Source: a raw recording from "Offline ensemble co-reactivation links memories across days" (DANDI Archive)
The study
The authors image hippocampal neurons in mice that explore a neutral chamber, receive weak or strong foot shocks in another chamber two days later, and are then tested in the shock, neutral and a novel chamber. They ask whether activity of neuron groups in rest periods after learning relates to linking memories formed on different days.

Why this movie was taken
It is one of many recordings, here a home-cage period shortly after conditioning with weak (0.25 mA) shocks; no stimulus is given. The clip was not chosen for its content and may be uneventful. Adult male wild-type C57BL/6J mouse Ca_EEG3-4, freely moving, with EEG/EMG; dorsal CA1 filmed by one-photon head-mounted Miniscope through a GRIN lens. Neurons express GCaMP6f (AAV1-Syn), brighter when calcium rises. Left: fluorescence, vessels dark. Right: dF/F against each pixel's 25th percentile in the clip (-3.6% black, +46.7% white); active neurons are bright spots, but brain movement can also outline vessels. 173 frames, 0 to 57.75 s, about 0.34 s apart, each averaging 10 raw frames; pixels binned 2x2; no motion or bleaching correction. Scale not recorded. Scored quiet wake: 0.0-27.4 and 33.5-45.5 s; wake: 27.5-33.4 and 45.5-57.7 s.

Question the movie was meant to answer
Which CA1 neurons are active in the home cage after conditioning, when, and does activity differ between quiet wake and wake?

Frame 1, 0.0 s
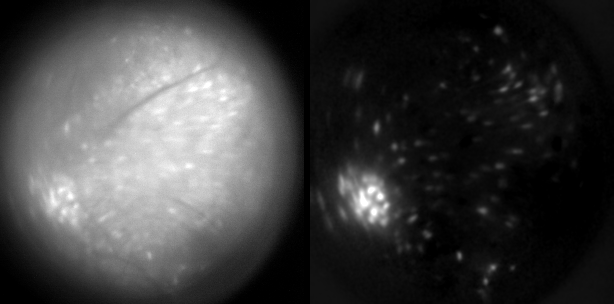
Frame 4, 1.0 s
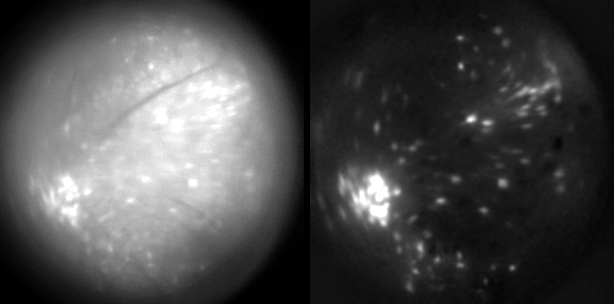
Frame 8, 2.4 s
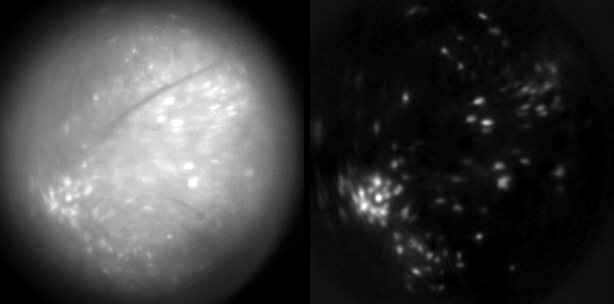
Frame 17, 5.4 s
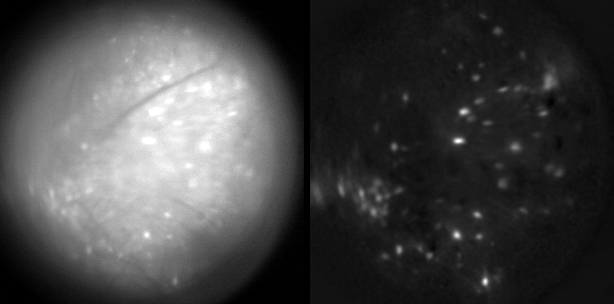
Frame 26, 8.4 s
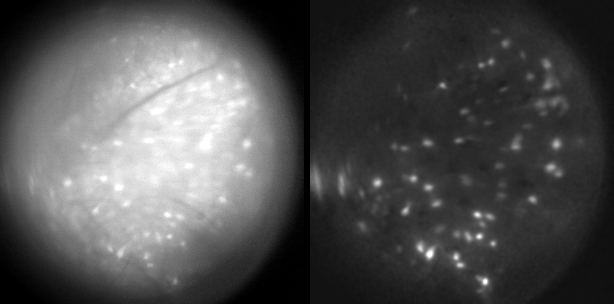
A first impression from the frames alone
Compact edge cluster peaks from outer to inner cells at the start of the clip. Frames: many touching somata are intense together inside a shared glow. The outermost cells fall first and the cells facing mid-field peak later, within about two seconds, while the rest of the field has only scattered active cells. Established knowledge: CA1 place or context cells are not usually clustered this tightly, and confined calcium waves have been reported after AAV-synapsin indicator expression. Inference: this could be a local pathological or subclinical wave, or focal shared input. If it is a wave, it would contaminate ensemble and co-activity measures taken from the same recordings. The clip starts mid-event, so the true onset is unseen.

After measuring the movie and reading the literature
Recurring local calcium surges in one memory-study mouse
In one mouse from a memory study, a patch of neighbouring hippocampal neurons lit up together for about two seconds while the rest of the view changed little, and strong patches flared in the same part of the view in three other recordings of that mouse, one of them before any shock, resembling known side-effect calcium waves of virus-delivered indicators.

What cannot be settled comes first. The wave reading needs a common front, a known scale, full-rate frames and local field potential. Scale is inferred only, the last two are missing, and the front test came out weak: within the 20 core cells, order is no better than chance (p 0.24).

The cluster itself is real. At the start of this home-cage clip a packed group of CA1 somata at the field's left margin is lit together, reaching 0.32 local dF/F when the usual framewise maximum is about 0.06, whatever baseline is used and in absolute units too. Fourteen of 18 neighbouring cells are active at once (p 0.003; 0.02 corrected for six movies), while the rest of the field rises 0.03. Motion is below half a pixel. Averaging and binning could blur the order but not create the patch.

The reported order is half right. Rim cells start high and cells toward mid-field join later, over about one to two seconds, also in the 16 that never clip. Decay is unordered, and cells do not peak in unison more than chance (8 against 9).

The other movies add recurrence. Of nine strong surges, six lie in the lower-left fifth of the field and three at one second site; the six come from four of this mouse's five movies, two of them before any shock. Two of the four other movies of this mouse pass the co-activity test, marginally after correction; 603 does not. The pre-shock home cage has only weak spots, one lower-left; the one other mouse has none. Travel direction does not repeat.

My best explanation, at about 0.5, is the aberrant microwave class that follows synapsin-AAV indicator expression (PMC11265795): vector, titre range, weeks of expression and region fit, and the larger events fit in size. Speed does not: published waves crawl at 5-25 um/s, and I find faster filling without a clean front; nor do cells stay on longer than elsewhere. A physiological local burst (0.28) and a focal discharge (0.14) stay open. The EEG was contralateral and not supplied.

The source paper, searched by keyword, describes population bursts but not focal surges. What is left as new is one mouse, with AAV-GCaMP6f in CA1, which the earlier paper's Table 1 did not list. Such surges could inflate co-activity between neighbours and deserve screening; no effect on the paper's conclusions was tested or is claimed.

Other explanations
1. Physiological local burst (shared input, ripple-linked ensemble): ~0.28. For: 14 of 19 members also fire later; transients not longer than elsewhere in 0 of 8 events (2.35 v 1.68 s here, p 0.054); no slow front. Against: packed footprint, seconds-long joint elevation, near-quiet surround; a large two-photon study found no clustering of CA1 place-cell firing locations, though tuning is not co-activity. 
2. Focal subclinical epileptiform discharge (indicator load, lens or aspiration injury): ~0.14, overlapping with the favoured reading. For: intense, focal, recurrent. Against: no rhythmic or generalising activity seen. Untested: EEG not supplied, and its lead was contralateral and above the dura. 
3. Artefact: ~0.05 for the event itself. Temporal averaging (10 frames), 2x2 binning and the 25th-percentile baseline cannot create it: it is in the fluorescence panel and survives other baselines and absolute units. They can blur or distort ORDER: 0.34 s sampling, clipping, scatter and the lost onset. The clip excerpt starts mid-event. Denser expression or better focus at the site could raise visibility there; not tested. 
4. Shock-induced reactivation: ~0.03. Two strong surges in 603 precede any shock. 
For the inward ORDER alone: chance or rim-versus-core differences, ~0.5.

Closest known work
Nearest: PMC11265795 (opened): aberrant hippocampal Ca2+ microwaves after synapsin-AAV indicators. Same: CA1, AAV1-Syn vector, confined neighbour recruitment, recurrence. Differs: two-photon imaging; GCaMP6s/6m/7f and RCaMP; AAV-GCaMP6f listed only for cortex; clear slow progression (5-25 um/s), which I did not find. Left as new: similar confined surges with AAV-GCaMP6f in CA1, one-photon, in one freely moving mouse. 
PMC4770289 (opened): kainate flashes and spreading calcium wave, miniature microscope, AAV-CamKII-GCaMP6f; drug-induced and field-wide. 
PMC12933062 (opened): no clustering of place-cell firing locations; bears on rival 1. 
PMC5604087 (abstract only): interictal-like events in transgenic GCaMP6 cortex. 
PMC10998915 (abstract only): viral GCaMP6s but not GCaMP6f in dentate gyrus induces seizures; counts somewhat against 6f toxicity.

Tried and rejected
Co-peaking count with shuffled peak times: main 8 v null 95% 9, 603 8 v 9, 607 8 v 9, 604 7 v 8 (none pass); 610 13 v 9 and the other mouse 598 13 v 12 pass. So this test does not separate the mice; the co-activity test with per-ROI circular shifts was chosen after seeing it. Plane fits for nine events: mostly weak, no common direction. Longer transients inside events: 0 of 8 significant. Same cells each time: weak footprint correlations. A single hotspot: 3 of 9 strong surges lie at a second site. Inward order in the core: p 0.24.

